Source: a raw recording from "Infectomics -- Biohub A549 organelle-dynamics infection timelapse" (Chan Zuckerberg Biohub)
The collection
Live A549 human lung adenocarcinoma cells carrying fluorescent reporters are imaged over time on Mantis, a combined label-free and light-sheet microscope, to follow organelles with and without virus. With this marker the archive holds 9 uninfected fields (well A2) and 45 fields given dengue virus at MOI 5 (five other wells).

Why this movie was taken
It is one uninfected control field from well A2, with no virus or vehicle added; fields of this well can overlap. Left panel: fluorescence, green = SEC61B (endoplasmic reticulum), magenta = pAL40 (viral infection reporter). From general knowledge, not the record, flavivirus sensors of this kind are anchored in the endoplasmic reticulum and move into the nucleus once the viral protease cuts them. Right panel: label-free phase of the same field, one plane. 67 frames, 30 min apart, from 3 h to 36 h after the other wells were infected; 0.227 µm per pixel. Fluorescence is a projection that may not span the whole cell depth, shown at fixed contrast with gamma 0.7; the brightest parts can saturate. Bleaching, drift and focus are uncorrected. The field was not chosen for any event.

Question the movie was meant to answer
Without virus, how do the cells, their endoplasmic reticulum marker and the reporter's level and location behave over this period?

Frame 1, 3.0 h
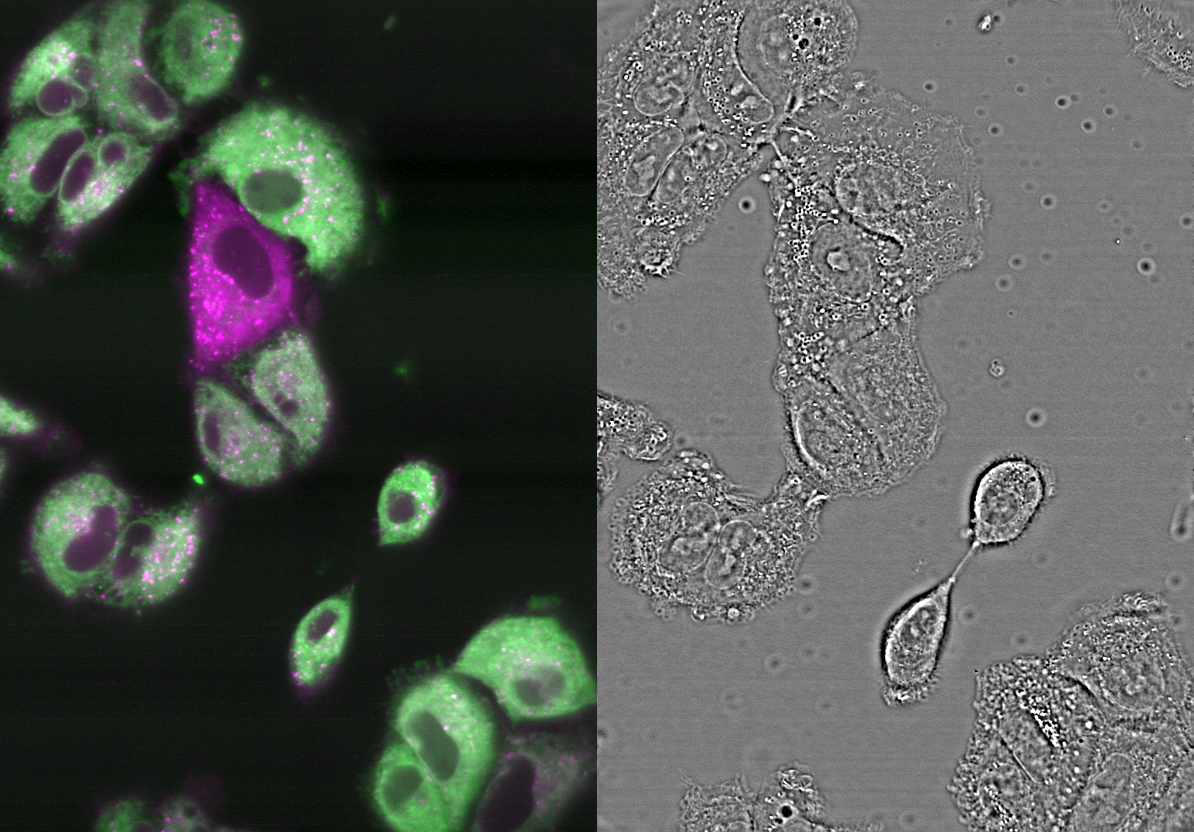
These A549 cells are uninfected lung epithelial cells, growing in small islands with open substrate around them. SEC61B is a subunit of the ER's protein-translocation channel, so its tag marks the membranes where secretory and membrane proteins are made. Dengue would remodel those same membranes, and its protease would release the pAL40 reporter, which, if built like other flavivirus sensors, would then enter the nucleus. Without virus, this field asks how stable both signals are on their own.

The reporter looks uncut for now: nuclei are darker than the surrounding cytoplasm in nearly every cell, with the dim nuclear haze probably coming from ER above and below. SEC61B fills the cytoplasm up to the nuclear edge, too densely to resolve tubules. Expression is uneven, as one cell carries very strong reporter and almost no SEC61B, so high reporter alone cannot indicate infection. Reporter puncta in most cells could be lysosomes, aggregates or autofluorescent granules.

The culture is probably proliferating. Two small, compact cells remain joined by a thin strand, most likely sisters late in cytokinesis that have not yet cut their bridge, though a single frame cannot exclude a migratory tether. Their neighbours are spread flat, with ruffled free edges and intact contacts.

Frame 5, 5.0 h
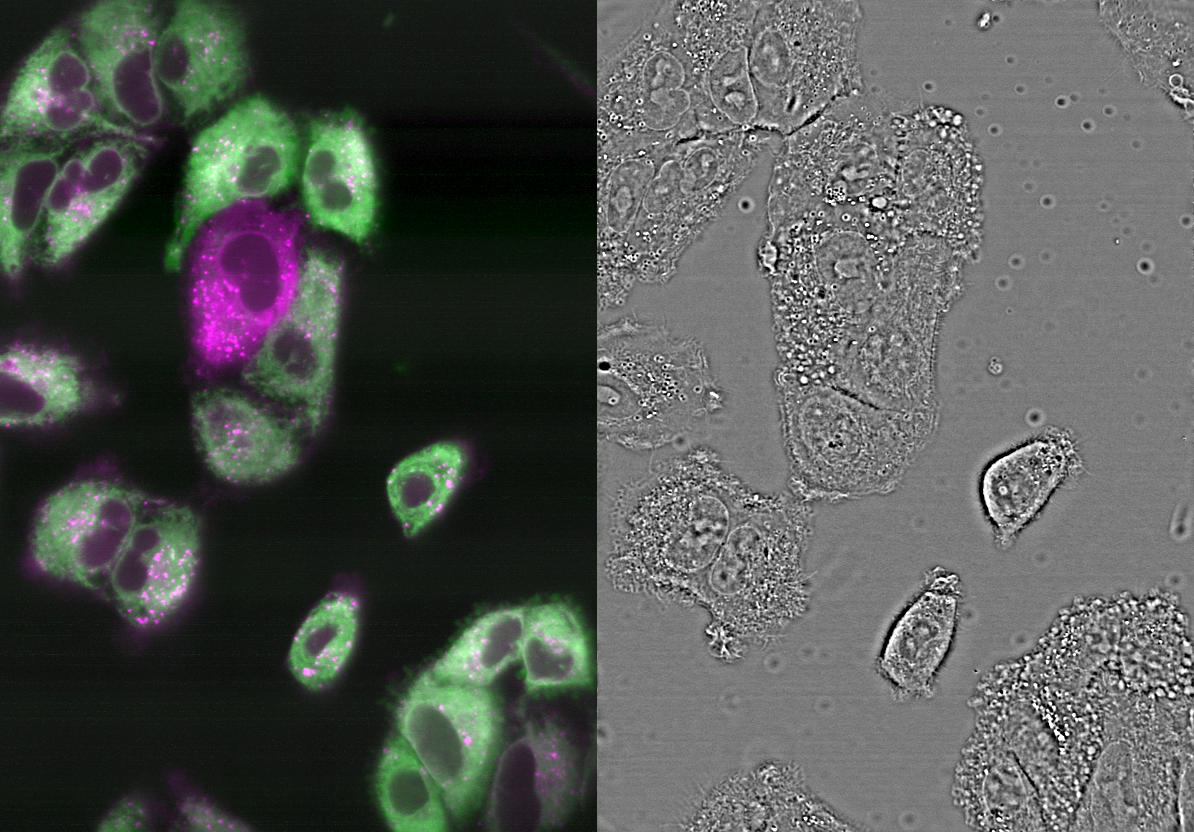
Two cells complete mitosis in this interval, confirming that the uninfected culture is proliferating. The broad cell above the strong-reporter cell rounds up by 3.5 h, leaving fine retraction fibres on the substrate, while its ER surrounds a central zone probably occupied by chromosomes and spindle. By 4.0 h it has become two daughters with lobed nuclei, which then respread. A cell in the lower island follows, rounded at 4.0 h and divided by 4.5 h.

Both daughters of the upper division inherit dense SEC61B and reporter puncta, and their nuclei again exclude most reporter, so nuclear-envelope breakdown and rebuilding leave no lasting nuclear signal. Their brightness is partly thickness while still compact. The strong-reporter cell also keeps a darker nucleus.

The tethered pair's strand thins at 3.5 h and is gone by 4.0 h, compatible with abscission. Yet both cells stay compact while new daughters spread within an hour, so recent division alone probably does not explain their shape.

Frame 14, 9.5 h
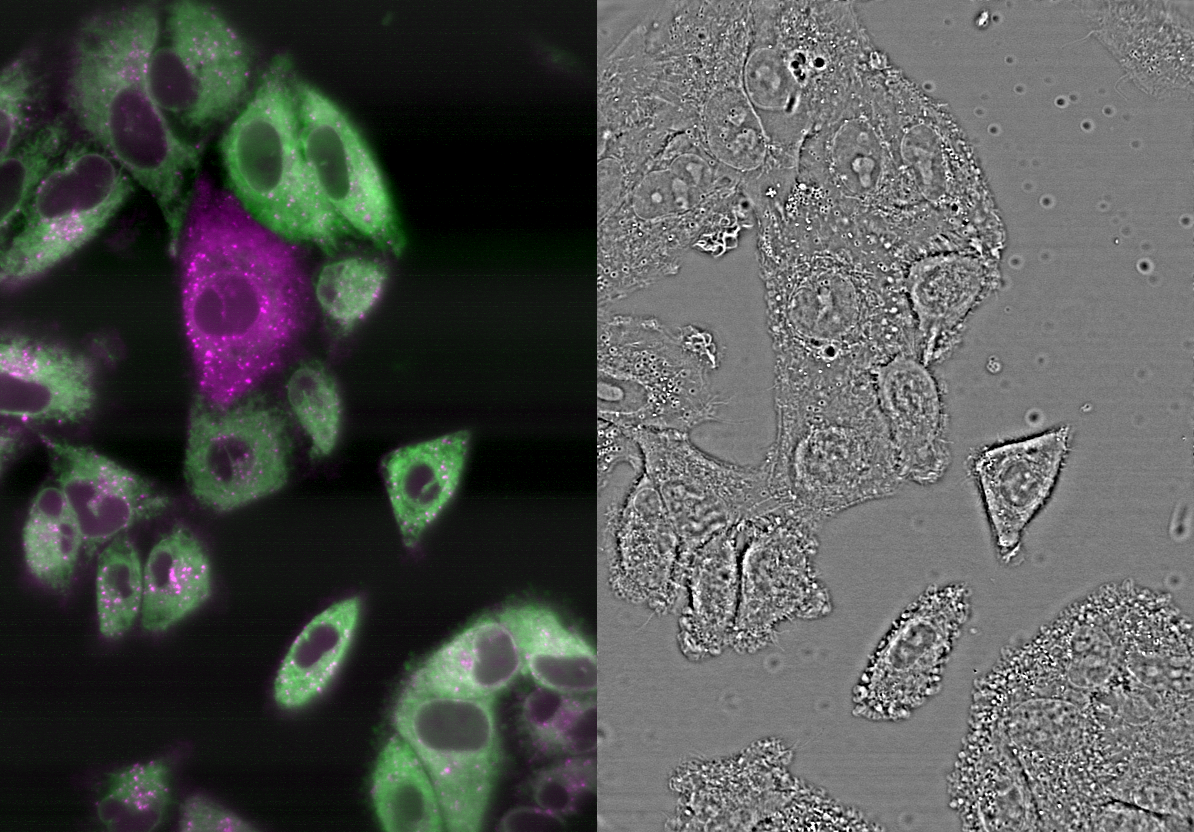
The uninfected culture keeps proliferating, with at least three more divisions. The cell beside the strong-reporter cell becomes two small daughters between 8.0 and 9.0 h. In the two-cell island to the lower left, one neighbour bulges at 8.0 h and is two rounded daughters by 8.5 h, while the other is a sphere with a central bar at 9.0 h, probably metaphase chromosomes, ringed by ER; by 9.5 h it too is two cells. Such near-synchrony suggests the neighbours were sisters, though chance is possible. A dim-SEC61B cell in the lower-right island probably divided as well, contracting at 8.5 h with its puncta clustered, and a sphere at the lower edge at 8.5 h is probably another mitosis.

The earlier upper daughters' lobed nuclei have become large smooth ovals, as expected when G1 nuclei re-expand. One daughter trails along the strong-reporter cell, then retracts and settles against its sister, so islands rearrange as they grow.

The strong-reporter cell dims as it broadens, probably mainly from thinning, although bleaching or lower reporter abundance could contribute. Its nucleus, like the new daughters', still excludes most reporter. The compact pair remains separate and undivided.

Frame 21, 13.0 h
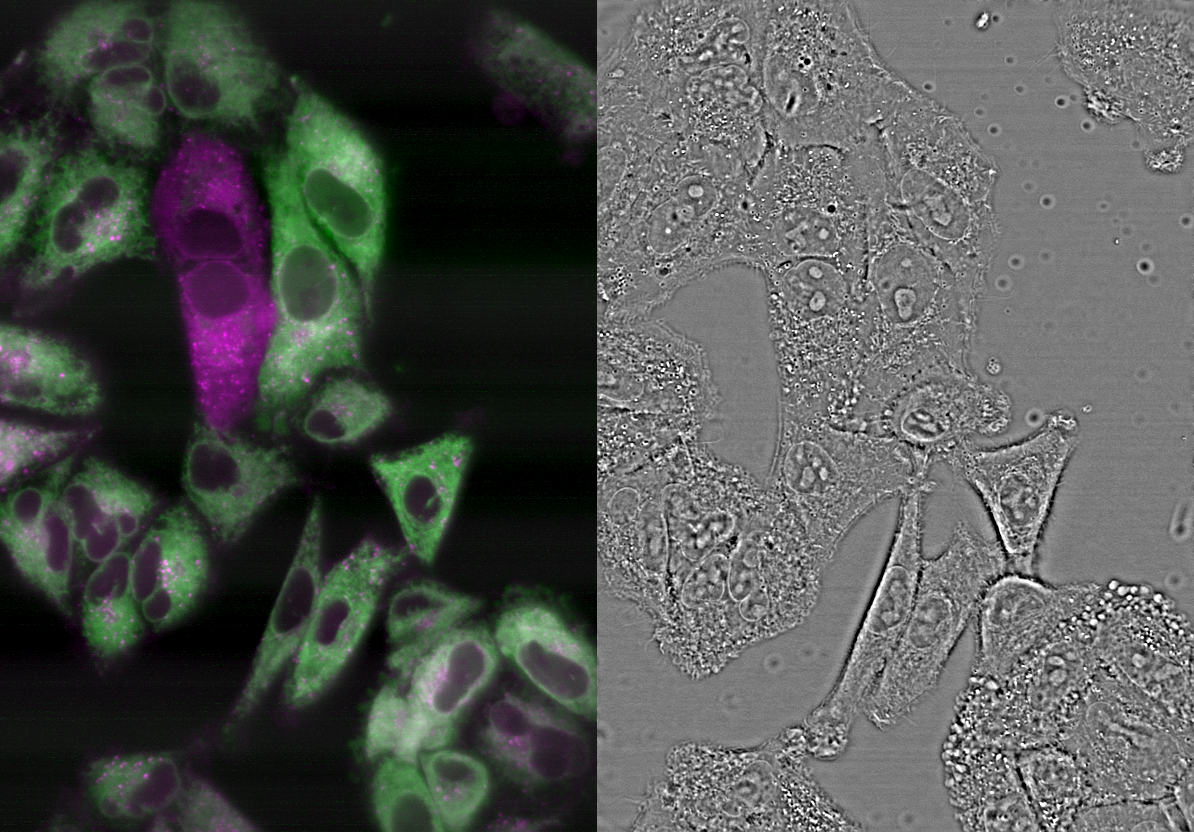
The strong-reporter cell enters mitosis and divides, directly testing whether abundant uncut reporter stays out of the nucleus. Still flat at 10.0 h, it is rounded by 10.5 h, with reporter surrounding a dark central zone probably occupied by chromosomes. By 11.0 h it is two cells, and by 12.0 h both have respread with large nuclei darker than their cytoplasm, the lower one hazier. Reporter brightens only modestly on rounding and dims as the daughters spread; its summed signal drops by about a third in the rounded cell, so the projection probably misses part of a tall cell. Both daughters inherit strong reporter and remain poor in SEC61B, as expected if expression level is a stable cell property.

Other cells divide too. The cell below does so between 10.0 and 10.5 h. An upper-island cell pulls back on retraction fibres at 11.5 h, its nucleus crossed by ER folds; it is already two round daughters at 12.0 h, and their nuclei are deeply lobed by 13.0 h. A SEC61B-bright cell in the lower-right island is rounded at 12.5 h, with two bands that are probably separating chromosomes, and has divided by 13.0 h.

The two small daughters born by 9.0 h leave their island: one elongates beside the lower compact cell, while the other appears to reach the lower-right island. The compact cells remain undivided, so motility, as well as division, is closing the gaps.

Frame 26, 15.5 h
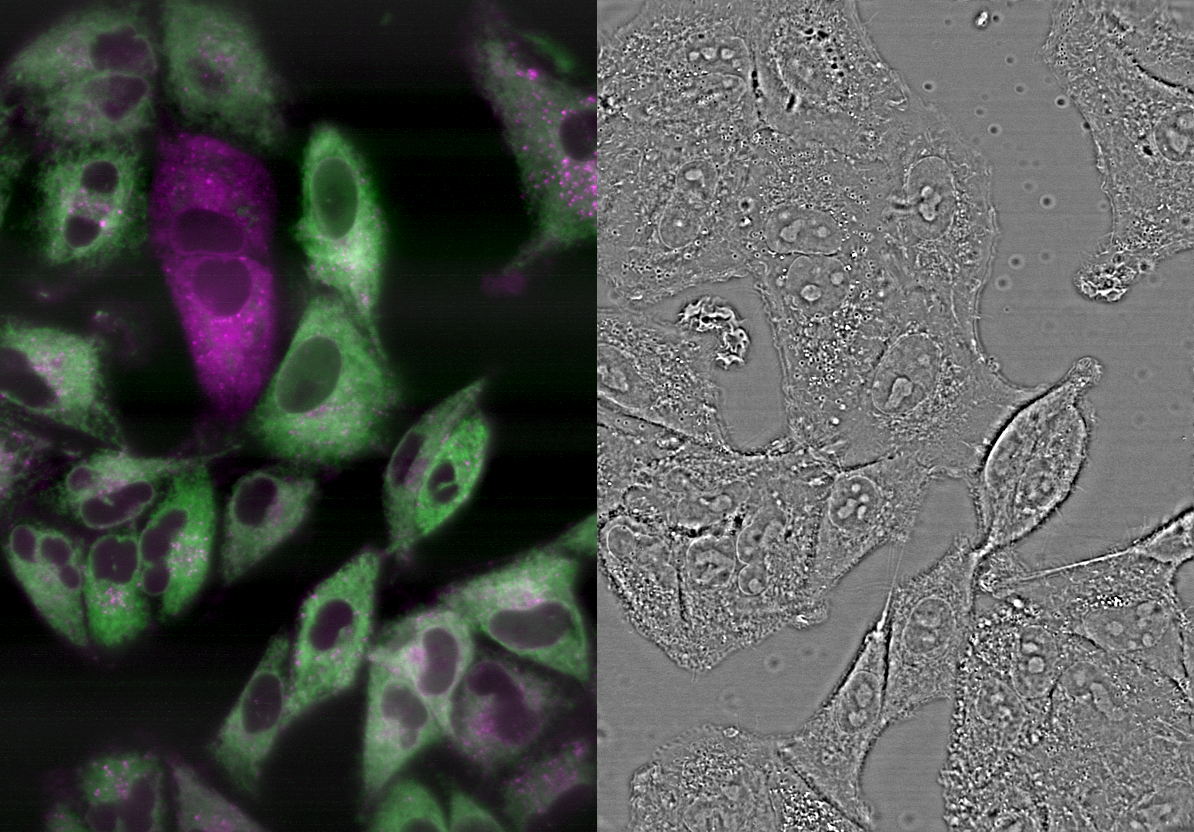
Migration dominates this interval; no complete mitosis is evident, and the cells are rearranging between islands. The small cell below the bright SEC61B sisters rounds at 13.5 h, but by 14.0 h it is again one cell with one nucleus, so this was probably contraction and detachment rather than division. It joins the upper compact cell, and by 15.5 h the two lie aligned. The elongated daughter pulls in its long upper process and shortens beside the lower compact cell, while the cell on the lower-right island slides along its edge, trailing a thin process. The nucleus of the lower bright sister advances about 21 µm into the space vacated, most of it before 14.5 h.

The strong-reporter daughters keep nuclei darker than their cytoplasm more than four hours after division, so reporter exclusion is stable without virus. The lower-left daughters' nuclei remain deeply lobed about six hours after birth: smoothing is therefore not universal after division, and lobing alone is a poor sign of recent mitosis or, by extension, infection.

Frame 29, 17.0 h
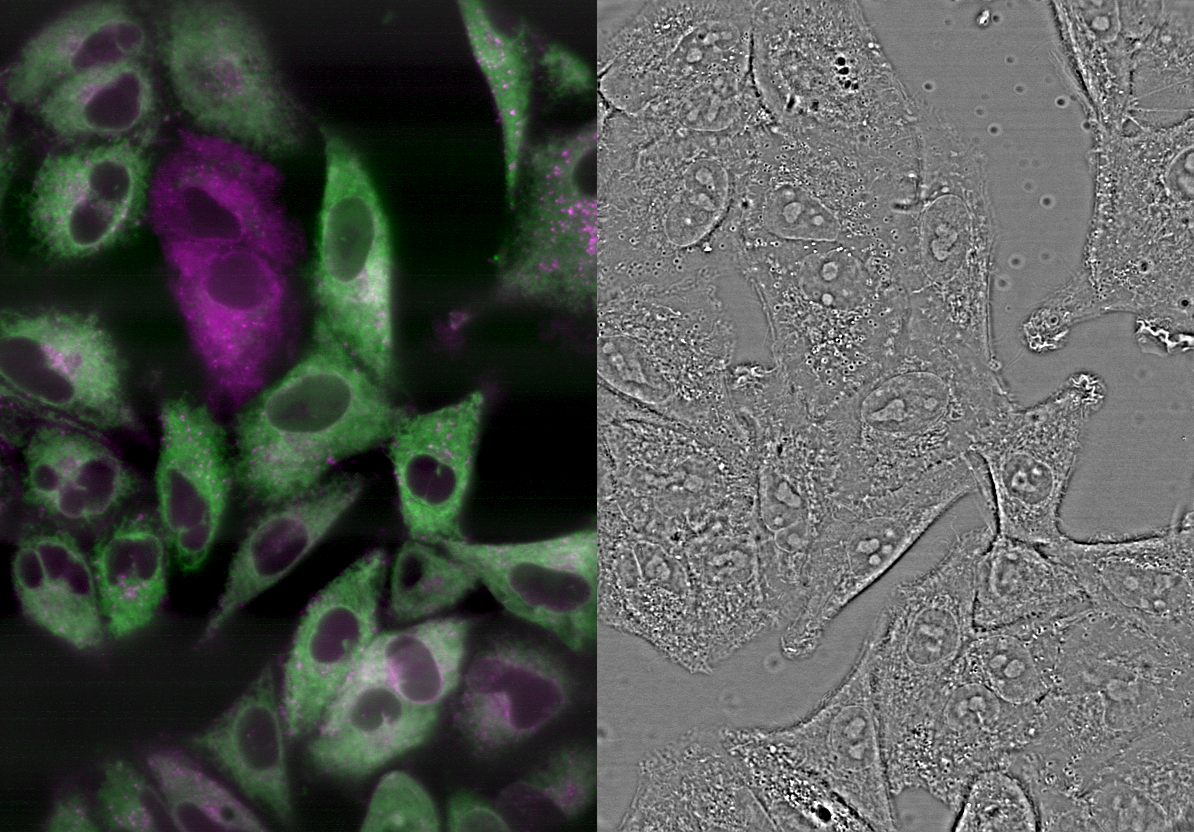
Migration still dominates, and the pair that had lined up now separates, so their contact was temporary. The dimmer-SEC61B partner slides down past the brighter one from 16.0 h, travelling about two nuclear lengths, and by 17.0 h is wedged into the lower-right island. The brighter partner flattens, its nucleus broadens, and it contacts both the lower bright sister and that island. This cell therefore bridges two islands, and its spreading shows that its compact shape was a reversible adhesion state rather than damage.

Nearby, the dim cell beneath the bright sisters stretches into a spindle, and the lower bright sister's nucleus turns as its body shifts, probably following cytoskeletal pull. A bright cell also leaves the lobed-nucleus cluster for the gap below the strong-reporter daughters. A slender SEC61B-positive cell enters along the upper-right island.

No division completes, although a cell at the lower edge may be rounding. The strong-reporter daughters still exclude reporter six hours after division, despite all this reshaping.

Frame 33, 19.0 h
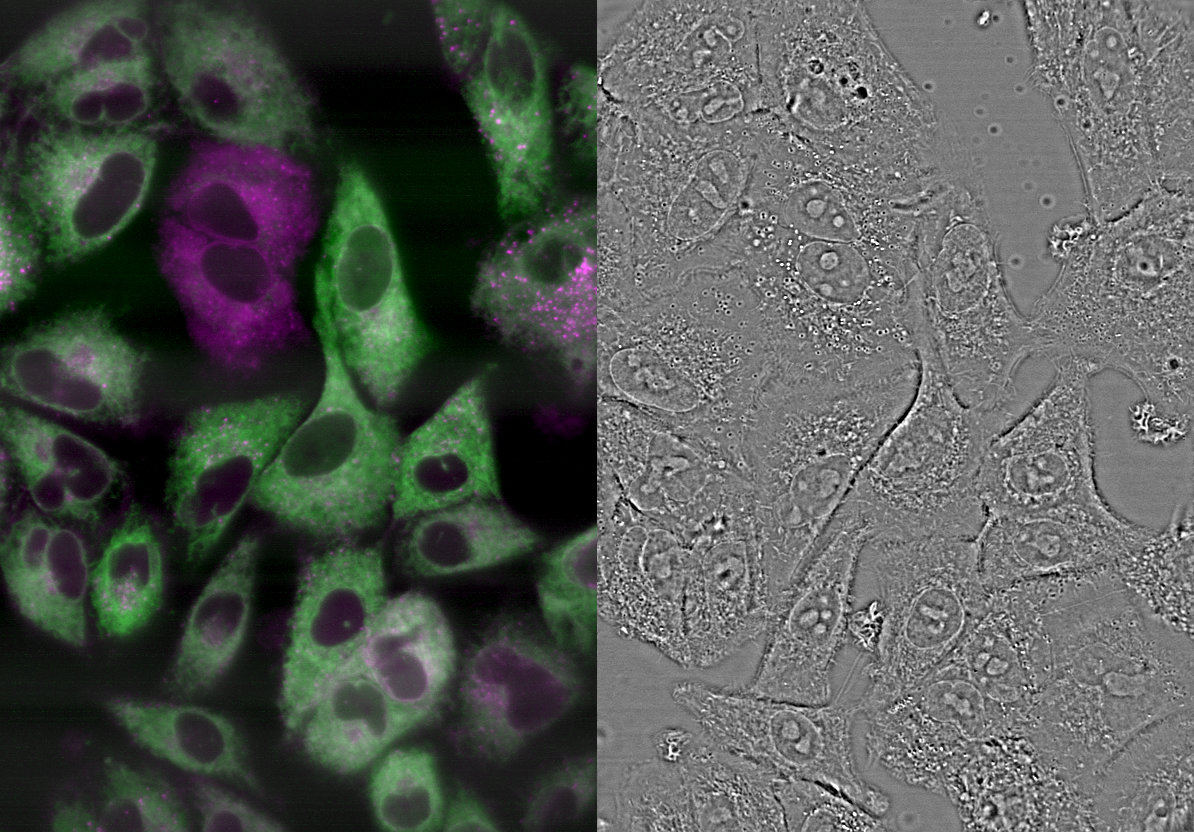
Migration continues to dominate, and the lower bright SEC61B sister now polarises. Its cell body moves down while its rear narrows from 18.0 h, leaving by 19.0 h a thin, ER-filled process along its sister. That suggests forward traction against a rear adhesion that has not released. The spindle-shaped cell below withdraws its upper process by 18.5 h and respreads lower, while the bright cell from the lobed-nucleus cluster meets the advancing sister. The dimmer partner of the separated pair spreads beneath the brighter one.

In the upper-left island, a nucleus that looked split in two by ER and reporter puncta reads as one body at 18.0 h, split again at 18.5 h and whole at 19.0 h. Its label-free outline stays a single elongated nucleus with a cleft, so ER lying in the cleft, more than a changing nucleus, probably makes and unmakes the apparent lobes. A neighbour's nucleus does become lobed without mitosis.

The suspected rounding cell at the lower edge is probably a real mitosis: at 17.5 h it is a sphere without a nuclear void, and at 18.0 h a smaller, blebbing cell with a lobed nucleus. A second daughter would lie outside the field.

Eight hours after division, the strong-reporter daughters still have dark nuclei, now with a visible reporter rim, which fits anchoring in ER and nuclear envelope.

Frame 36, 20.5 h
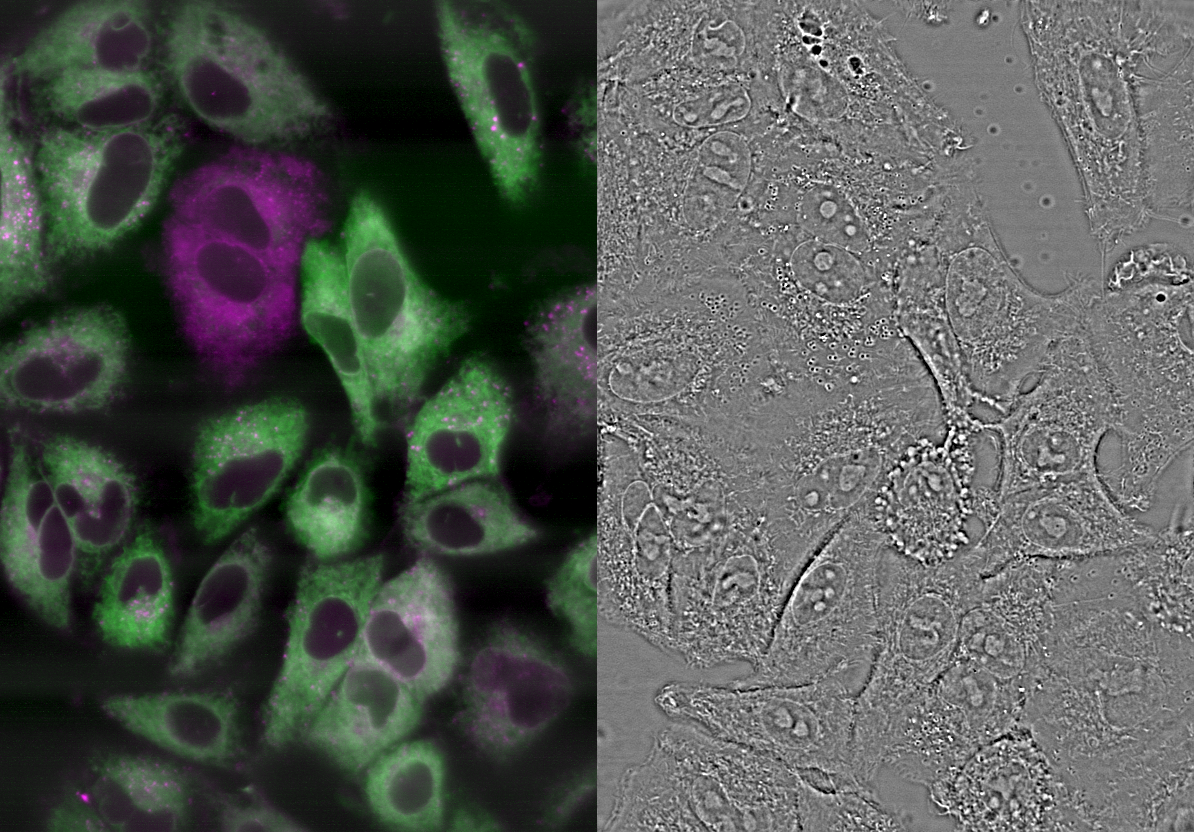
Division resumes: the lower bright SEC61B sister enters mitosis without fully withdrawing its long rear process. At 19.5 h its body has contracted and its ER surrounds an irregular central zone, probably chromosomes and spindle, while a thread ending in an ER-filled bulb still reaches its sister. By 20.0 h it is two cells. The upper daughter respreads along that track and by 20.5 h is stretched beside the undivided sister with an elongated nucleus, so the retained adhesions probably guided it. The lower daughter stays compact and covered in bleb-like bumps, probably a weakly adherent, contractile cortex during respreading. The thinning process at 19.0 h may therefore partly reflect pre-mitotic retraction, not just migration.

If this is the sister born by 4.0 h, its cycle took about 16 h, indicating vigorous growth.

Both new nuclei have SEC61B-marked rims and no reporter accumulation. The strong-reporter daughters also remain excluded about 9.5 h after division.

